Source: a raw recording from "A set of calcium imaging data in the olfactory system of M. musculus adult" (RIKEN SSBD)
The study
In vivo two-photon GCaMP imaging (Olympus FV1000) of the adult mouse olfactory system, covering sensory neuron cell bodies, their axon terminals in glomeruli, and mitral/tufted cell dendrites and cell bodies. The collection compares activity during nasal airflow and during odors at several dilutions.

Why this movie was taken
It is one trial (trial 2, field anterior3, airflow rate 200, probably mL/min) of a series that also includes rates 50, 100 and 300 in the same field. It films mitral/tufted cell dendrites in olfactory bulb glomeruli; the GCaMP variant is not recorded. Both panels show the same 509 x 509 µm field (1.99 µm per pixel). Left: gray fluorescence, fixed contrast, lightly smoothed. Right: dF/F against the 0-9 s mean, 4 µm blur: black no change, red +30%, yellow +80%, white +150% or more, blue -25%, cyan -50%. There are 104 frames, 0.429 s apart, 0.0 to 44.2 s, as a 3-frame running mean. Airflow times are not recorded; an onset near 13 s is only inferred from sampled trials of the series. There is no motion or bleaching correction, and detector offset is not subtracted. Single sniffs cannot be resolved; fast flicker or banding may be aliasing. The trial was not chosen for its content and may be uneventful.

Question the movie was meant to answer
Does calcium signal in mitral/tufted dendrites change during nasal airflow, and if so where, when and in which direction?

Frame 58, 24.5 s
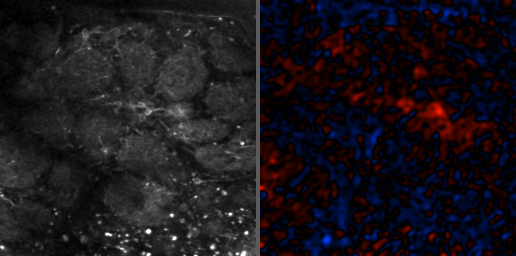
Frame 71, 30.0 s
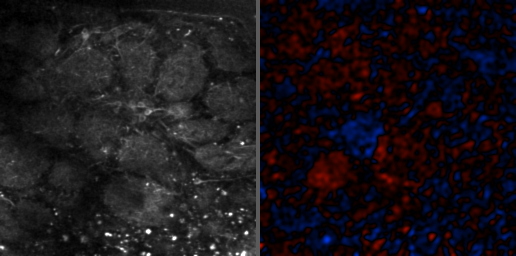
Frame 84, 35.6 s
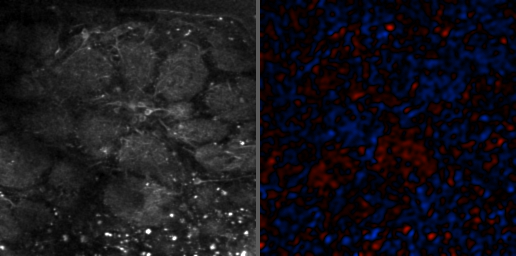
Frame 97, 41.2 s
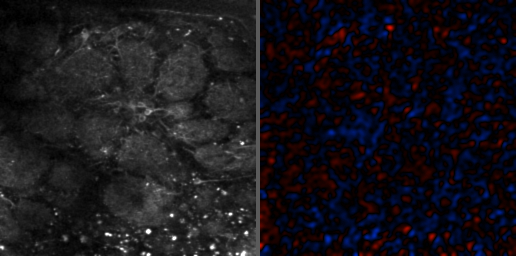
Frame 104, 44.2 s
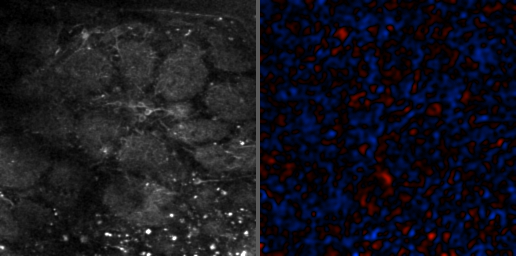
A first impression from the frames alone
A strong responder stays below its resting calcium level for many seconds after the response. Seen: nearly all of this tuft is below baseline from 24.9 s, by about 5-7% until 30 s and about 4% late on, with a sharp edge against the rising glomerulus below it. Other strong responders, such as the small and elongated glomeruli, return to baseline without a comparable dip. Earlier notes report recurrence in three repeat trials and a deeper dip at rate 300. Inference: local inhibition, adaptation of sensory input or afterhyperpolarization could cut its resting activity. Bleaching should also affect the equally bright elongated tuft, so it explains the selectivity poorly.

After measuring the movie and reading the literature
One glomerulus dims below rest after strong airflow
In 4 of 4 trials with strong airflow in one mouse field, one cluster of nerve-cell branches in the smell centre fell 8-11% below its resting calcium-indicator signal for several seconds after its response, while four neighbours that were excited for longer did not; the cause is untested.

The cause of this dip is untested, and two expected tests came out against a simple account: excitation does not predict it across 15 regions (Spearman -0.15, p=0.58), nor does baseline variability across the field. What follows is about one glomerulus in one field.

Airflow drives most mitral/tufted tufts here to 1-3.5 times above rest. When the responses collapse near 24 s, which I infer is the end of airflow, the central glomerulus goes below its own baseline: -10.4% at 25-30 s in the main movie, with a minimum of -11.1% at 26.2 s. The other strong trials give -8.2, -10.6 and -10.4%, so 4 of 4; no other region of the 15 is below -5% in all four. The nearest is far-right-top, 2 of 4. Four regions excited at least as much show it in 0 of 16 region-trials.

Three results narrow the claim. At 30-36 s only 3 of 4 trials stay below -5%. At 38-44 s the rate 50 trial is at -5.2% too, so the late part is not specific and part of it is shared decline. And the weak trials (-3.3% at rate 100, +0.1% at rate 50 in the same window) are not clean controls: their responses ended earlier, and the rate 50 trial reached -7.3% before 24 s, from an already falling baseline. A deeper dip at 300 is not supported.

Processing is unlikely to have made it. The running mean joins only neighbouring frames, and every third frame from frame 59 is below the lowest baseline frame, 16 of 16. The colour panel shows it too, and the gray panel is not clipped. Trial baselines do not fall, against bleaching; drift is the same in the rate 50 movie. A small focus shift and local blood absorption remain open: pattern correlation is slightly lower in the main movie, and loss is nearly equal at all brightness levels there. Inhibition from the brightening left neighbour is unlikely, because it brightens equally at rate 50 without the dip.

I favour a real fall in resting calcium (about 75%), from reduced drive or from inhibition, which cannot be told apart. The nearest paper opened, PMC8059884, reports glomerulus-specific suppression and biphasic glomeruli for odors, usually with reduced glutamate. What may be new is the several-second dip after airflow without added odor. The likely source paper was not available and may plot it. This is a repeatable but modest new case of a known kind.

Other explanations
1) Bleaching of active indicator, about 3%: central baselines 0.1363, 0.1356, 0.1366 (200 trials 1-3) and 0.1373 (300_1) show no loss, and 0 of 16 region-trials with equal or greater excitation dip; trial order and intervals unrecorded. A shared slow decline does contribute to the late part. 2) Motion or focus, about 7%: same lateral drift without the dip in 50_3; all quarters of pixel brightness fall. Against my reading: the fine-pattern correlation is lowest in the main movie (0.937, others 0.952-0.961; base-base 0.98), so a small axial shift is not excluded. 3) Local blood absorption, about 15%: time course fits and it can be confined to a glomerulus (general knowledge); against it, four longer-excited regions do not dip. I withdraw the argument that brighter pixels lose more: with bins chosen in another trial, the main movie is nearly flat (-10.3, -9.4, -10.2, -11.1%), though 200_3 and 300_1 grade from -7.5% to about -12%. A uniform shadow fits the main movie. 4) Lateral inhibition from the rising neighbours, under 5%: the left one rises 17.9% in 50_3 while the central is at +0.1%. Inhibition from other glomeruli untested. 5) Different starting level, under 5%: baseline scaled to neighbours 0.98-1.04 in all six movies, falling to 0.88-0.93 in strong trials and 0.97-0.98 in weak.

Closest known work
Nearest: PMC8059884 (opened): glutamate and calcium imaging on mitral/tufted tufts. Same: glomerulus-specific suppression below baseline, including biphasic excited-and-suppressed responses (26 of 748 glomerulus-odor pairs, glutamate); suppressed calcium nearly always came with reduced glutamate. Differs: odors of a few seconds, suppression scored from odor onset to 0.5 s after offset. Left as new, if the source does not show it: a dip lasting several seconds after a strong response to airflow without added odor, in one glomerulus. PMC13116878 (opened): stable glomerulus-specific basal activity, partly driven by airflow; no dip after airflow in passages read. PMC11908152 (opened): excited and suppressed mitral/tufted glomeruli in the same field, odors; no long post-offset dip in passages read. PMC4585128 (opened): habituation of later responses after 30 s of odor, from reduced peripheral input; measures responses, not resting level. PMC3610170, PMC8275716, PMC8127944 (opened in part): different design. PMC4463813 (abstract opening only): mitral afterhyperpolarisation.

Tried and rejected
Rejected or withdrawn: deeper dip at 300 (one trial, equal); dip scaling with excitation across regions (-0.15, p=0.58; a check: +0.37 on overlapping discs, meaning less dip with more excitation); baseline variability as predictor; greater loss in brighter pixels as evidence for dendritic signal (nearly flat in the main movie); late dip as specific to strong airflow (50_3 is -5.2% at 38-44 s). A dim lower-left patch (68,234) falls about 12% with little net excitation but also in weak trials, and is noisy; not pursued. Checks failed and were rerun; a check ended in an error after its main output, its last check was redone; a check was refused (no searches left).

